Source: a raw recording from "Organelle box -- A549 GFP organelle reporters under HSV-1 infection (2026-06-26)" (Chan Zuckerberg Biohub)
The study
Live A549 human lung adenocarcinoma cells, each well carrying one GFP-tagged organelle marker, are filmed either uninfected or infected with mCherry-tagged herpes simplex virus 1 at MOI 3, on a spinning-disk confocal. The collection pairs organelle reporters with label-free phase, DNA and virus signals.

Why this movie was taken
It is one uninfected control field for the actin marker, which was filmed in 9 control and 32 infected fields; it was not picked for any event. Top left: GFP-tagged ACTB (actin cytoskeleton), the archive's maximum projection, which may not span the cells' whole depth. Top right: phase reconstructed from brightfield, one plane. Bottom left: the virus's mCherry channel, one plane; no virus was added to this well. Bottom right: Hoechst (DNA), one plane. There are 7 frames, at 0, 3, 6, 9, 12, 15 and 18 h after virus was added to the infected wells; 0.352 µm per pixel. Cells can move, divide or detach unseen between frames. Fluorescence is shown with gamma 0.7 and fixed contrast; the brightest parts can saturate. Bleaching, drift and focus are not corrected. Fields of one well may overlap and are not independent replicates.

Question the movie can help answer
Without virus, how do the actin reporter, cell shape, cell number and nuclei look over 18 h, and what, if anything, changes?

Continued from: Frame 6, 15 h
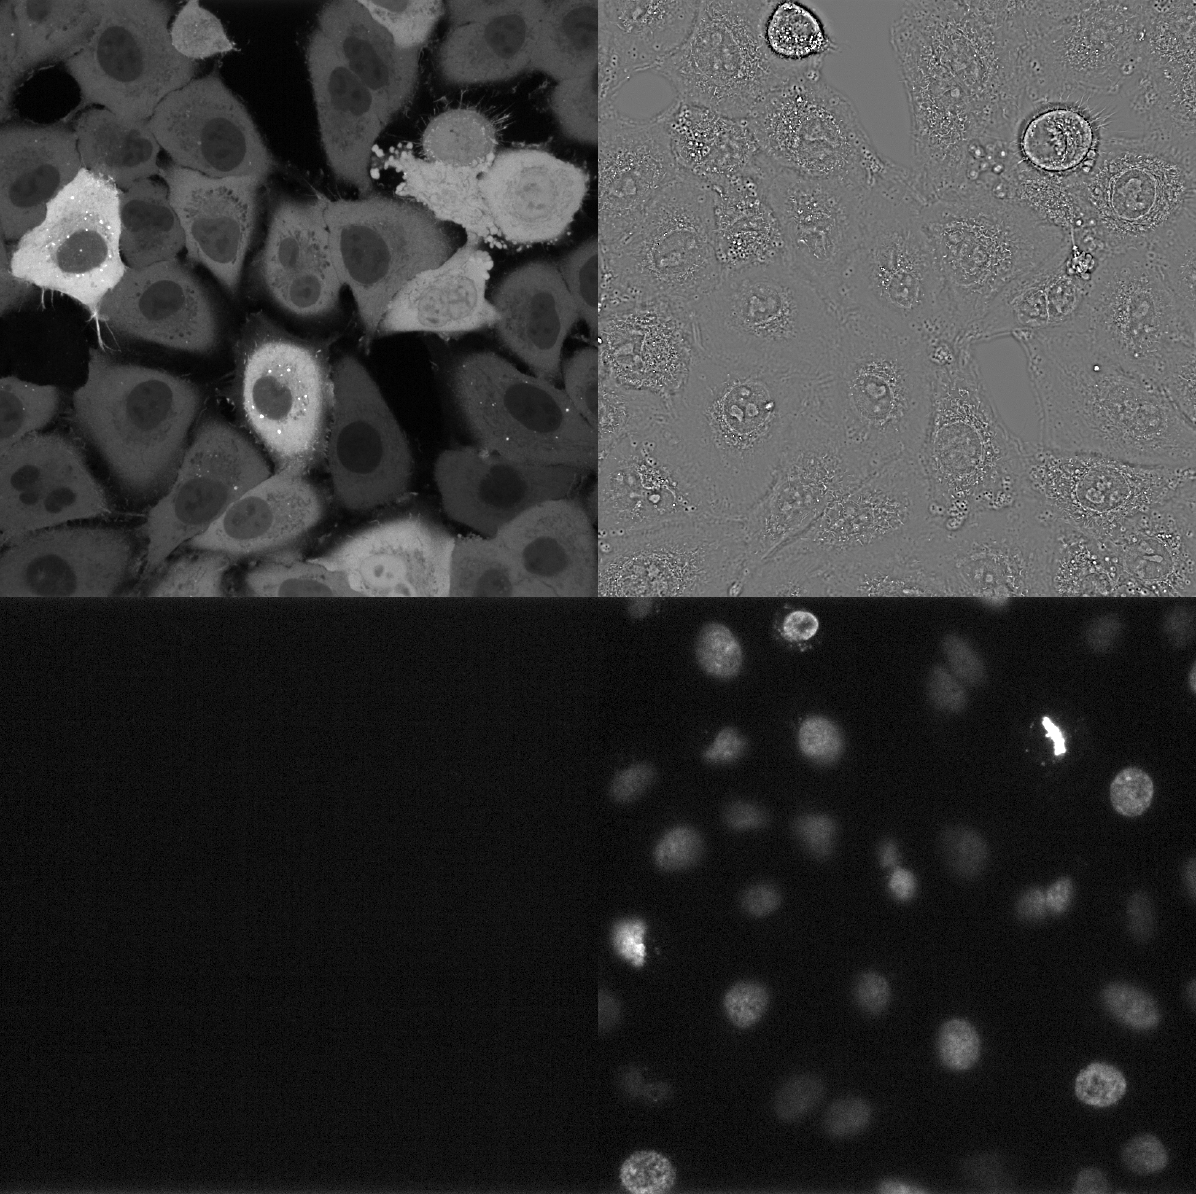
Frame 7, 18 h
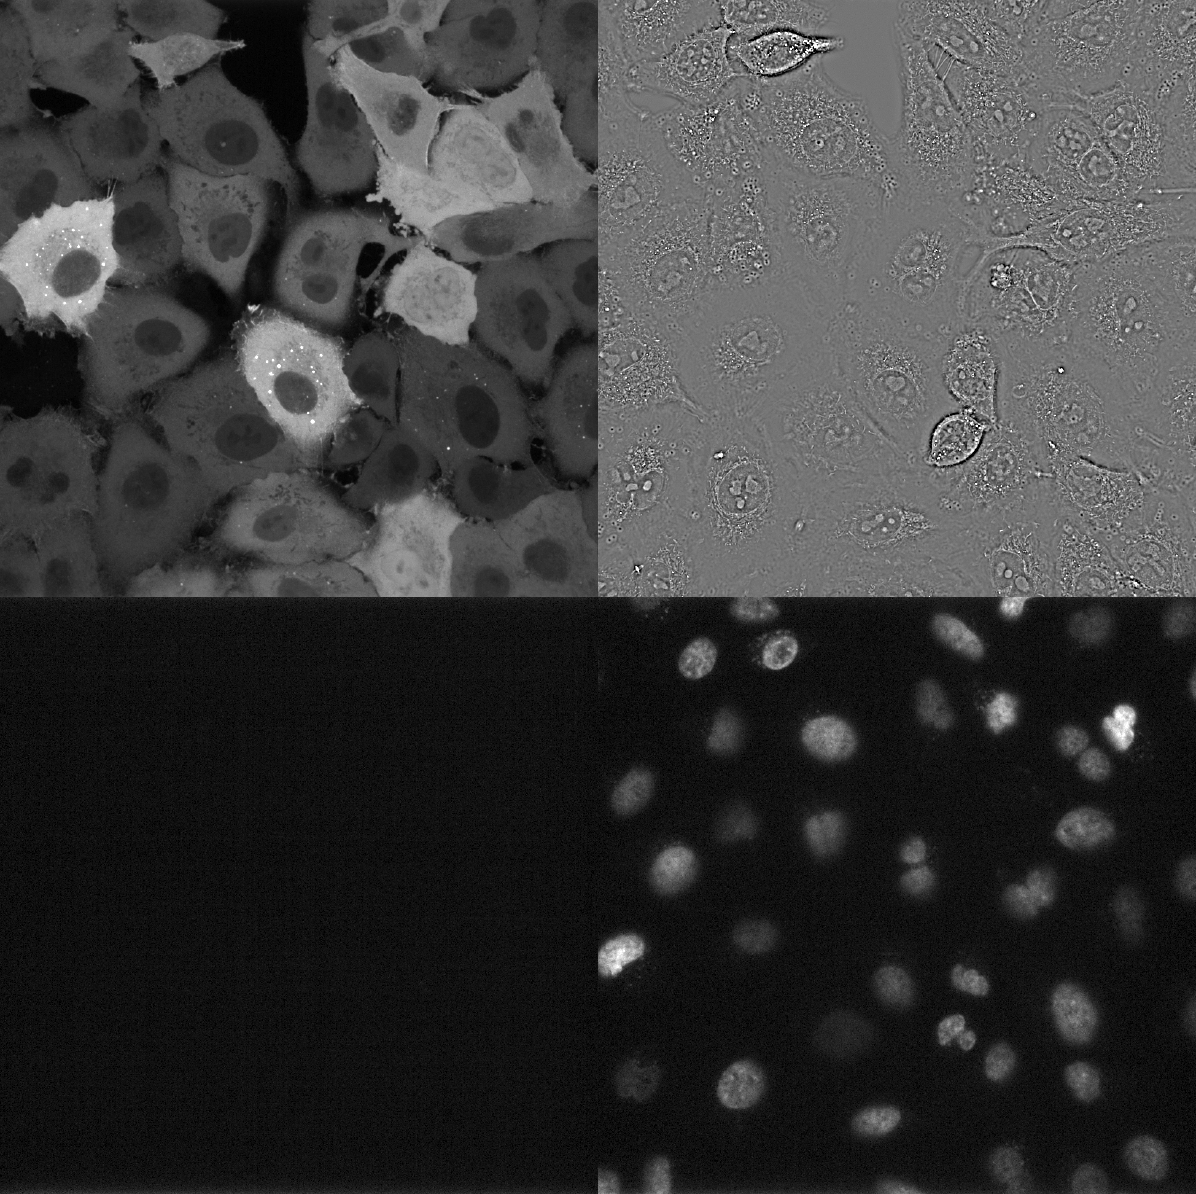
The uninfected culture is still dividing and filling its open space. The once-tufted metaphase cell has probably completed division: its likely daughters, about 43 µm apart, have spread on either side of a bright neighbour. Their lobed nuclei suggest early G1. In the former central gap, a low-reporter cell with a large nucleus appears to have given rise to two small cells with lobed nuclei about 19 µm apart, still touching at a neck, one still rounded. Just beyond them another large nucleus is replaced by two about half its size, a probable further division. The punctate cell beside them has spread into the remaining space.

The bright cell between the metaphase daughters had one round nucleus and now shows two small ones about 12 µm apart with no clear cell boundary between them, from division without obvious separation or from fragmentation. The blebbing cytoplasm has become a smoother, spread sheet with a few beads left, so the blebs were mostly reversible. The spindle-shaped cell has extended thin processes at both ends and its nucleus is intact, so its compact phase was reversible. The bright daughters have stopped separating, at about 88 µm, but the central one has broadened with a ruffled, spiky edge.

The paired and lobed nuclei persist, so virus is not needed to produce them. Over 18 h, nuclei increased from 29 to about 44, counting those cut by the edge, though migration may contribute, while the virus channel stayed dark.

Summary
Uninfected A549 cells use one actomyosin system for spreading, migration and division, and this culture used it to fill most of its open substrate over 18 h. At 0 h, cells bordered wide gaps and one very bright cell was in mitosis. By 3 h it had given two daughters, which respread, lost contact by 9 h and were about 86 µm apart by 15 h. Division continued: a freshly divided pair and a possible metaphase plate at 6 h, telophase with retraction fibres at 9 h, two mitoses at 12 h, metaphase at 15 h and probable new daughters at 18 h. Rounding and respreading accompanied these divisions, as expected when cortical tension rises and then relaxes. One cell can be followed through the sequence: it bore an actin tuft at 0 h, migrated about 50 µm by 3 h with the tuft in front, lost the tuft and spread by 6 h, enlarged its nucleus, rounded into metaphase at 15 h and probably left two daughters by 18 h. A separate spindle-shaped cell repeatedly lengthened and shortened without dividing. Blebs on one piece of cytoplasm at 15 h mostly gave way to a spread sheet.

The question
The movie answers this partly. GFP-actin stayed mostly diffuse and usually dimmer in nuclei, with spikes, ruffles and retraction fibres at margins, and it differed widely between cells throughout. Cells changed from separated shapes at 0 h to a nearly continuous layer at 15 and 18 h: cell-free area in phase fell from about a third to 6%. The reporter alone overstates the gaps, because one left-edge cell from 9 h carries almost none. Nuclei rose from 29 to about 44, counting those cut by the edge, and the mitoses at 0, 9, 12 and 15 h support proliferation; two other fields of this well rose from 26 to 39 and from 22 to 34. Most nuclei stayed smooth, but lobed or paired ones were more frequent here from 12 h. No virus signal appeared, whereas in an infected field the mCherry signal rose clearly by 9 h. Migration across the edges, 3 h gaps and few fields prevent a division rate or well-wide baseline.

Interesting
1. Lobed nuclei became more common here: strongly indented outlines rose from 2–3 at 0–9 h to 7–9 at 12–18 h. The two other control fields had 3–9 at every time with no steady rise, so this is probably background variation plus recent divisions rather than a trend of the well. One probable telophase daughter has a waisted nucleus at 12 h and two nuclear bodies at 15 and 18 h. Segregation errors, failed cytokinesis, incomplete reassembly, or Hoechst and light damage could explain these. I am fairly sure of the shapes, not the cause. Histone and lamin imaging every few minutes, with dye-free and low-light controls, would test it.

2. Bright puncta became more prominent in the two strongly expressing daughters between 6 and 18 h, while their overall GFP declined. They could be actin aggregates from overexpression or vesicle-associated actin; confidence is moderate. Phalloidin, endosome markers, photobleaching and endogenously tagged actin would separate these.

3. Nuclear exclusion of GFP-actin varied: the bright daughters had dark nuclei, whereas some other bright cells toward the upper right had nuclei about as bright as cytoplasm. This could reflect different importin-9 import and exportin-6 export (PMC6694222), or overlying cytoplasm in the projection, so confidence is low. Z-stacks with exportin-6 or importin-9 depletion would test it.

